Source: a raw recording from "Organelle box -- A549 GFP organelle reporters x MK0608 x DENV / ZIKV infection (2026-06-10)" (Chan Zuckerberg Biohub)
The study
Live A549 human lung adenocarcinoma cells carry one GFP organelle marker and one mCherry virus reporter per well. They are imaged with or without dengue or Zika virus, and with MK-0608, an inhibitor of viral genome replication, or DMSO, its vehicle.

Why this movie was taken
It is one of many fields in the collection, not chosen for what it shows. This field (well D1) was given dengue virus and 30 µM MK-0608; other movies with this marker cover infected cells in DMSO and uninfected cells with drug or DMSO. Top left: GFP-SEC61B, an endoplasmic reticulum marker. Top right: label-free phase, one plane. Bottom left: mCherry pAL40, a dengue infection sensor; from general knowledge, not the record, such sensors are anchored in the endoplasmic reticulum and enter the nucleus once cut by the viral protease. Bottom right: merge, GFP green, mCherry magenta. Four frames, at 0, 6, 12 and 18 h after the first; filming began a few hours after virus was added, dose not given. 0.352 µm per pixel. GFP is a maximum projection that may miss part of the cell depth; fluorescence is reduced in size, at gamma 0.7, and bright parts can saturate. Drift, focus and bleaching are uncorrected; cells may move, divide or detach unseen between frames.

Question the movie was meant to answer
Where is the sensor signal in cells given dengue virus and MK-0608, and do it, the endoplasmic reticulum marker or the cells change over 18 h?

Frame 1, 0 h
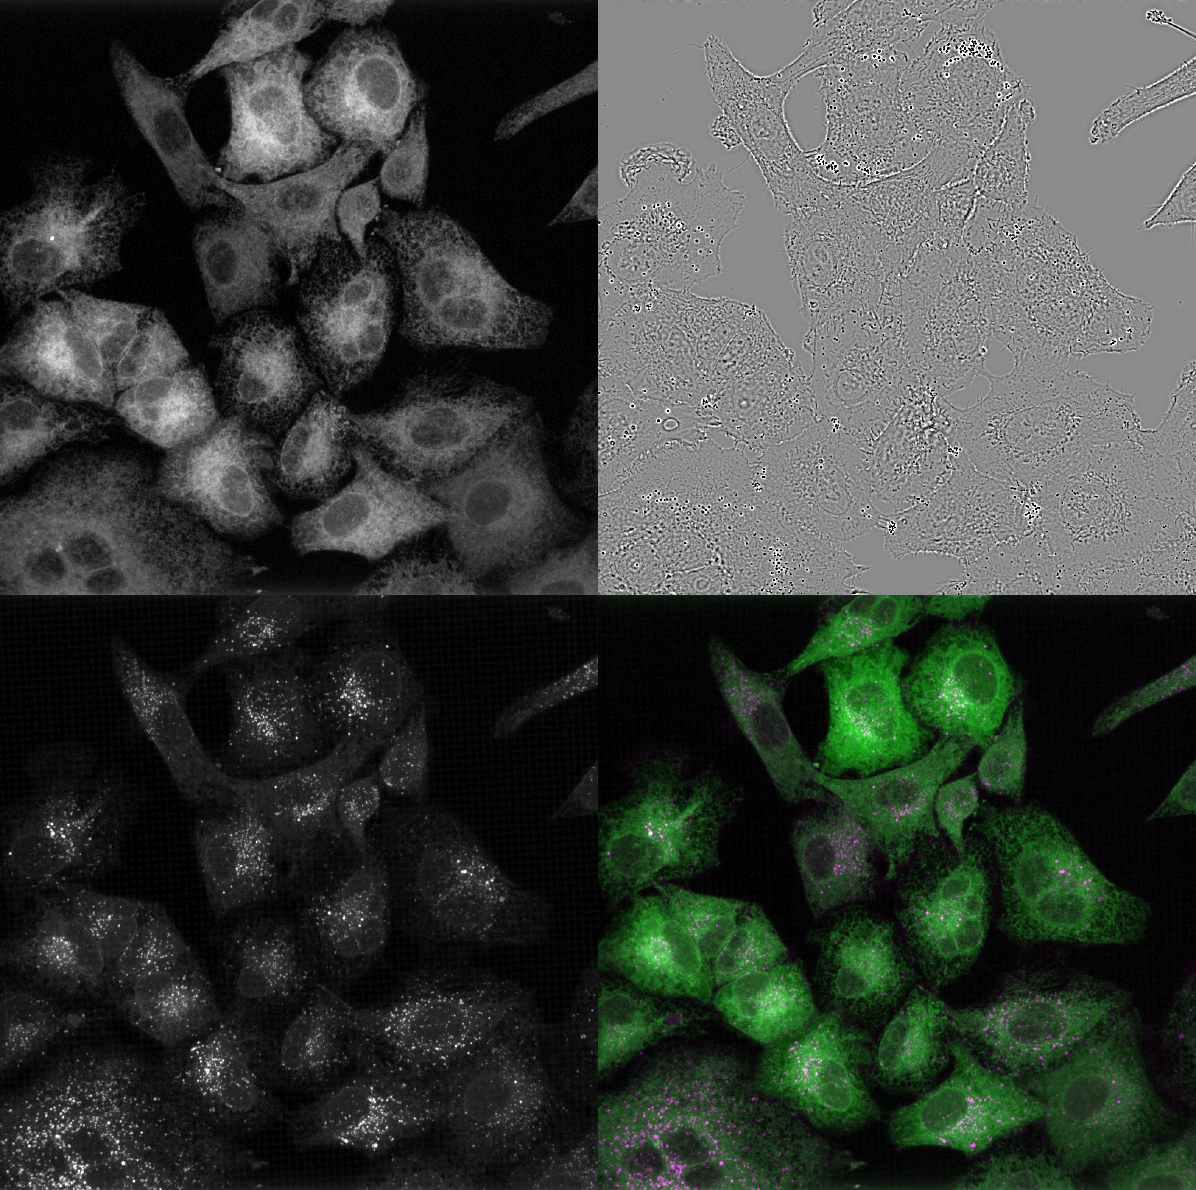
These A549 cells carry the machinery dengue depends on: an endoplasmic reticulum (ER) where the virus translates its polyprotein, cuts it with NS2B-NS3 protease and, in other work, folds the membrane into replication sites. MK-0608 is a nucleoside analogue that blocks RNA synthesis by the viral polymerase. Incoming genomes can still be translated, but without amplification little protease should build up, so the sensor should mostly stay uncut and out of the nucleus.

At this first time point the ER looks intact. SEC61B outlines nuclear envelopes, fills dense perinuclear sheets and opens into a lacy network toward the thin cell edges. Expression varies between cells, and several, including the giant cell at the lower left, hold multiple or lobed nuclei, which is common in this aneuploid line and need not be viral.

The sensor shows a faint cytoplasmic haze plus many bright puncta clustered beside nuclei, and no nucleus clearly outshines its cytoplasm, so there is no sign of widespread cleavage. The puncta do not follow the ER network; they are probably lysosomes or related compartments, where mCherry resists degradation. The cells are spread and attached. This early, low cleavage could reflect the drug, too little time, or cells that were never infected.

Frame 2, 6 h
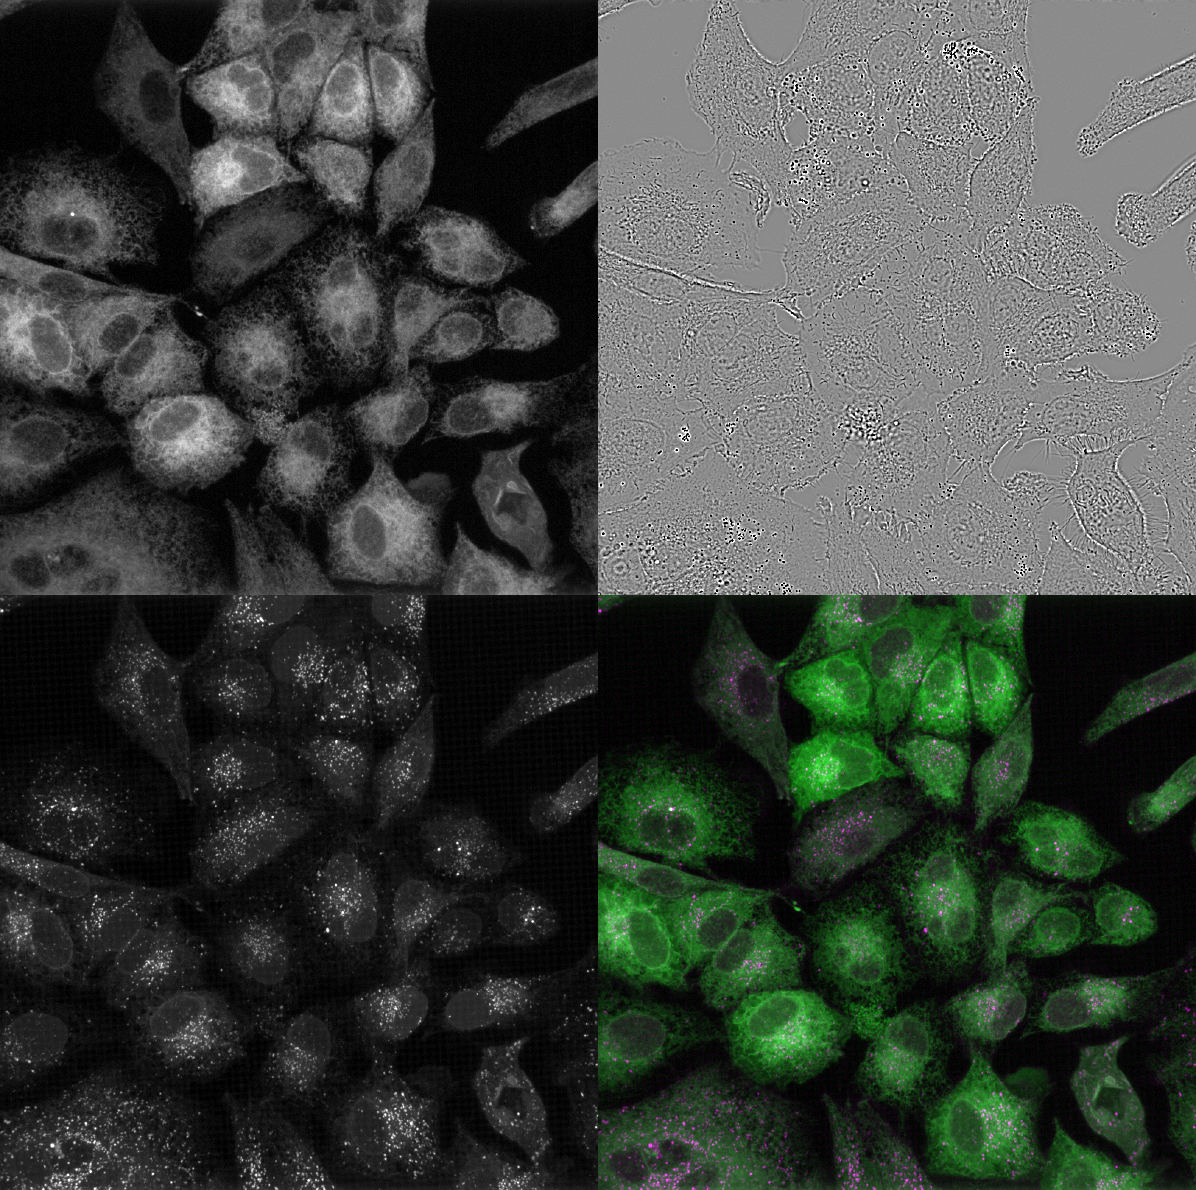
The cells keep crawling and repacking, with no culture-wide damage to the ER or loss of cells. The upper cluster now holds more and smaller cells, which could be daughters or immigrants; six hours between frames is too long to tell. SEC61B still marks nuclear rims, perinuclear sheets and peripheral network, so there is no general ER collapse. One narrow cell at the lower right is an exception: it has no round nuclear rim, and bright ER folds border an angular gap from which the sensor is also largely excluded, while phase shows retraction fibres at its edge. It is probably entering mitosis, when the envelope breaks down and chromosomes keep ER out; cells with similar ER-free gaps also occur in an uninfected field. A stressed, distorted nucleus remains possible.

Sensor puncta still dominate. Some nuclei show as faint, smooth discs, but this is no more than in uninfected fields of the same series, so it cannot be read as cleavage. A little early cleavage could hide under that baseline. Infected cells without drug are already ahead in other fields at this time, with a number of clearly filled nuclei, so the quiet nuclei here fit MK-0608 holding back protease supply.

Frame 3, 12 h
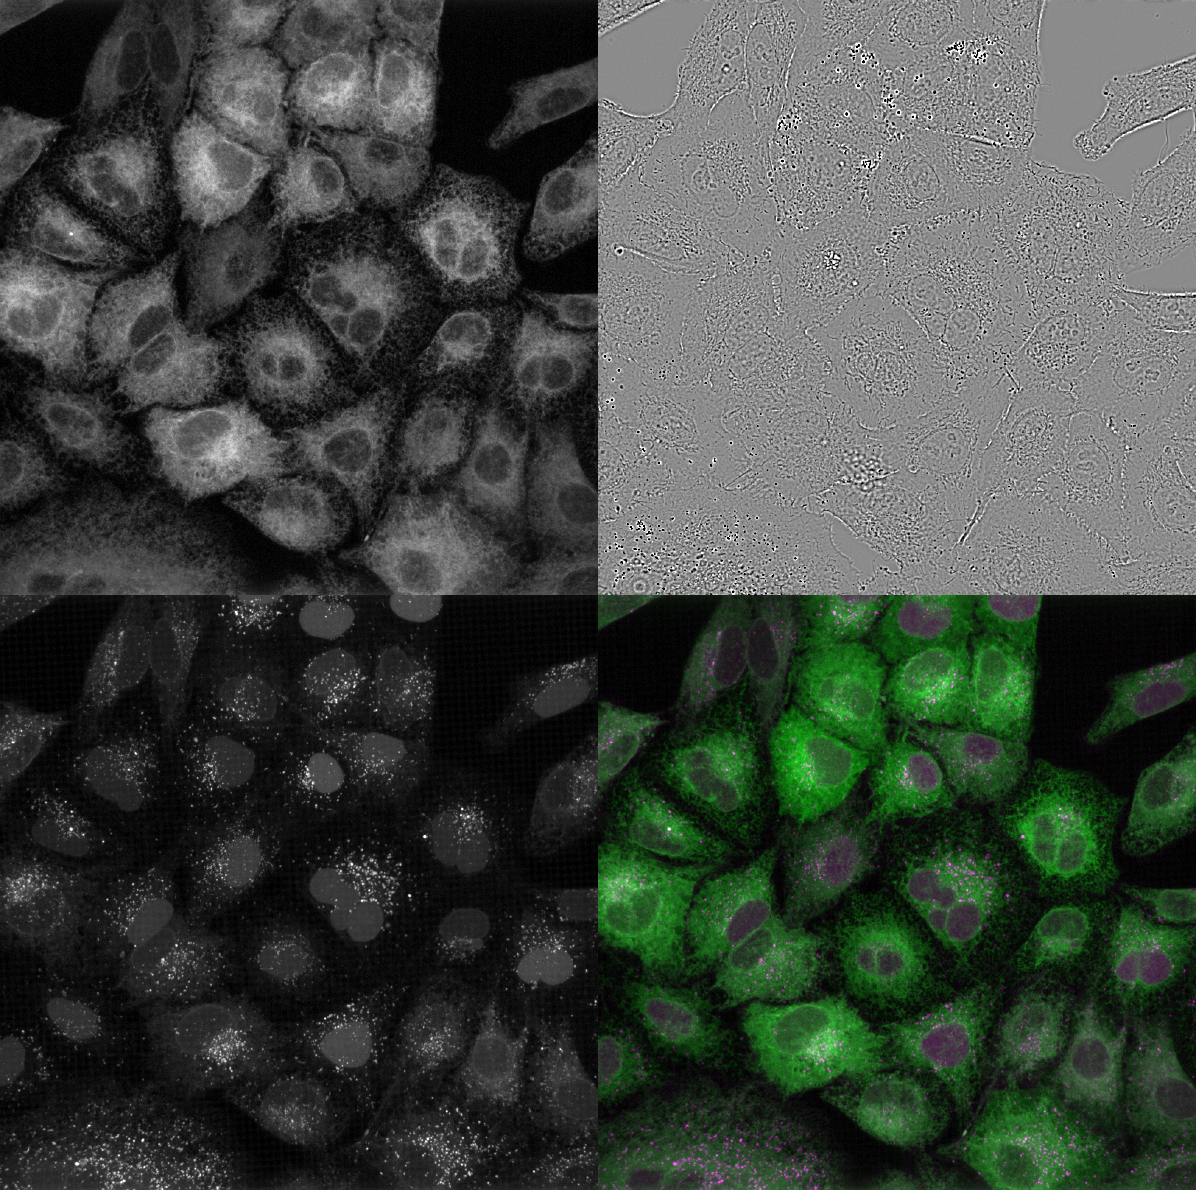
Many cells now carry the sensor in their nuclei, the clearest change so far. Smooth mCherry fills whole nuclei above the surrounding cytoplasm, including every lobe of the large central multinucleate cell, while puncta remain beside them. Adjacent cells differ: in the touching pair left of centre, one nucleus is much brighter than the other, and the narrow cells at the upper left keep nuclei no brighter than their cytoplasm. That patchiness is what cell-by-cell infection would give, with NS2B-NS3 cutting the sensor loose. Uninfected fields, with or without drug, show no such filling at this time, so leakage or uneven expression is an unlikely main cause.

My 6 h expectation that MK-0608 would keep cleavage low holds only partly. Most nuclei are already filled in infected fields given DMSO at this time, so signal here is later and weaker. Protease translated from incoming genomes could build it up slowly, or the polymerase block may be incomplete; this field cannot separate these.

The ER has not reorganized alongside this: SEC61B still marks nuclear rims and lacy networks, even around sensor-bright nuclei. In DMSO many infected cells have by now packed SEC61B into a bright mass beside the nucleus, so cleavage here proceeds without that change. Cells have spread into gaps with no widespread death, and the cell with the angular ER gap is no longer identifiable; it may have divided.

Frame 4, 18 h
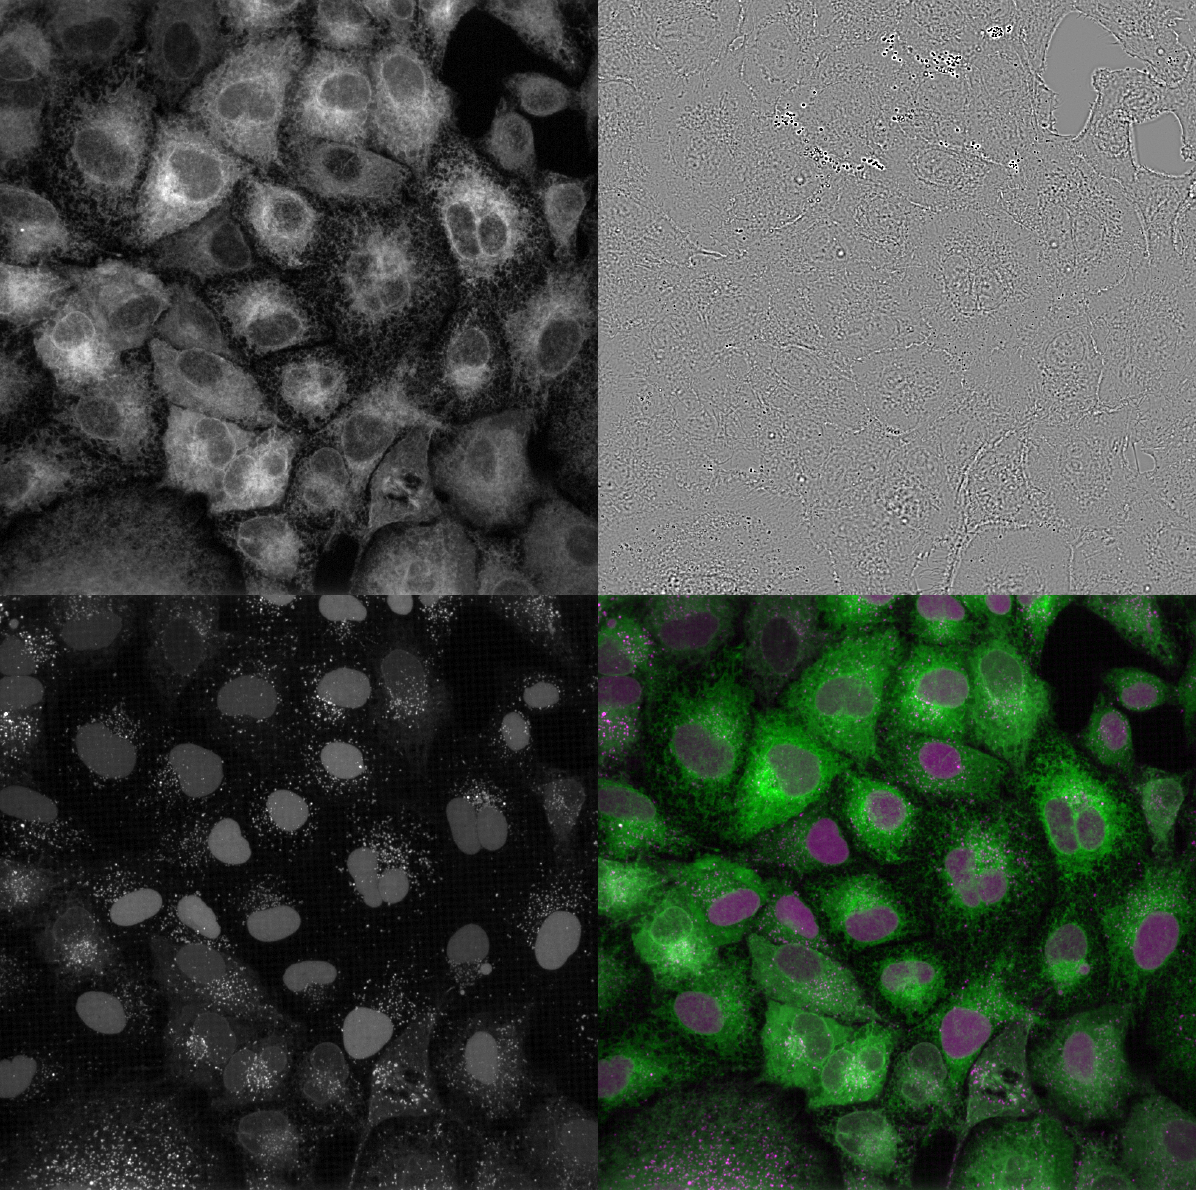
Sensor keeps accumulating in nuclei, and in more cells than at 12 h. Smooth mCherry now fills about two thirds of nuclei well above a dark cytoplasm, while cells with dim nuclei, such as the bright-ER cluster near the bottom, keep a cytoplasmic haze. That opposite pattern in neighbours fits NS2B-NS3 releasing sensor from the ER cell by cell. Uninfected cells with or without drug keep the haze and do not fill their nuclei over the same 18 h, which argues against virus-independent build-up. Puncta persist in both kinds of cell, and in uninfected ones, so they do not report cleavage.

MK-0608 therefore has not prevented the signal, but it has probably delayed it: infected DMSO fields had more filled nuclei six hours earlier. Incoming genomes may yield enough protease for slow build-up of released sensor, or replication may be only partly blocked.

The ER keeps its nuclear rims and lacy network, even around sensor-bright nuclei, without the compact bright mass beside the nucleus that SEC61B forms in many infected DMSO cells. One lower-right cell lacks a nuclear rim and has two dark gaps in its ER that also exclude sensor. This is probably a dividing cell with its chromosomes; once its envelope opens it cannot hold sensor in a nucleus, so it says nothing about infection. The layer remains attached and crowded, without widespread death.

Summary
Dengue translates its polyprotein at the ER, where the NS2B-NS3 protease matures it. A sensor anchored there should be freed by the protease and enter the nucleus, while MK-0608 should stop genome copying and so limit protease supply. At 0 h the sensor was mostly a faint cytoplasmic haze plus perinuclear puncta, probably lysosomal, as in uninfected cells. At 6 h nuclei had not risen beyond the uninfected baseline. By 12 h many nuclei were clearly filled, unevenly between neighbours. By 18 h about two thirds were filled well above a dark cytoplasm, while a minority, including the bright-ER cluster near the bottom, kept the haze. Such a shift fits cleavage spreading cell by cell, although cleavage itself was not measured. SEC61B kept marking nuclear rims, perinuclear sheets and a lacy periphery throughout, apart from two cells, at 6 and 18 h, that were probably dividing. The layer became more crowded, covering about 68% of the field at 0 h and 94% at 18 h, without widespread death.

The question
The movie shows where the sensor goes: puncta and haze at 0 and 6 h, many filled nuclei at 12 h and most at 18 h. Two uninfected fields, one with drug and one with DMSO, show no such filling, so the signal depends on virus. Two infected DMSO fields fill earlier, with some bright nuclei at 6 h and most by 12 h, so this field runs roughly six hours behind; a second field of the same drug well agrees. One well per condition was compared, so a difference in virus dose or cell density is not excluded. The ER marker shows no consistent reorganization here, whereas many infected DMSO cells gather SEC61B into a bright juxtanuclear mass by 12 to 18 h. Cells move, crowd and survive. The movie does not show whether the protease comes from incoming genomes alone or from incomplete inhibition. In Vero cells this compound almost abolished Zika antigen at 11 µM, and reported EC50 values for several flaviviruses, dengue included, are 5 to 15 µM [PMC4862633], so some escape at 30 µM is conceivable.

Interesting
1. Sensor-bright cells lose their cytoplasmic haze by 18 h, and all lobes or nuclei of the central multinucleate cell fill at 12 h. Released sensor probably draws on one shared cytoplasmic pool that becomes largely depleted. I am fairly confident of the pattern, less of the cause. Blots for cut sensor and a protease-resistant sensor would test it.

2. Under MK-0608 the sensor reaches nuclei but SEC61B does not condense beside them, although in DMSO the two go together. In other work dengue raised perinuclear ER signal in step with a comparable sensor's nuclear signal [PMC9640912]. ER remodelling may need more viral protein or active genome copying than sensor cleavage does; or these cells may simply lag and condense later. Confidence in the contrast is moderate. Longer filming with NS3 and double-stranded RNA staining would separate these.

3. Several cells with strong SEC61B have dim nuclei at 18 h, especially in the bottom cluster, but across the field nuclear sensor and surrounding SEC61B are essentially uncorrelated. The cluster may be related cells that escaped infection or were infected late. Confidence is low. Lineage tracking with viral NS3 staining would test it.

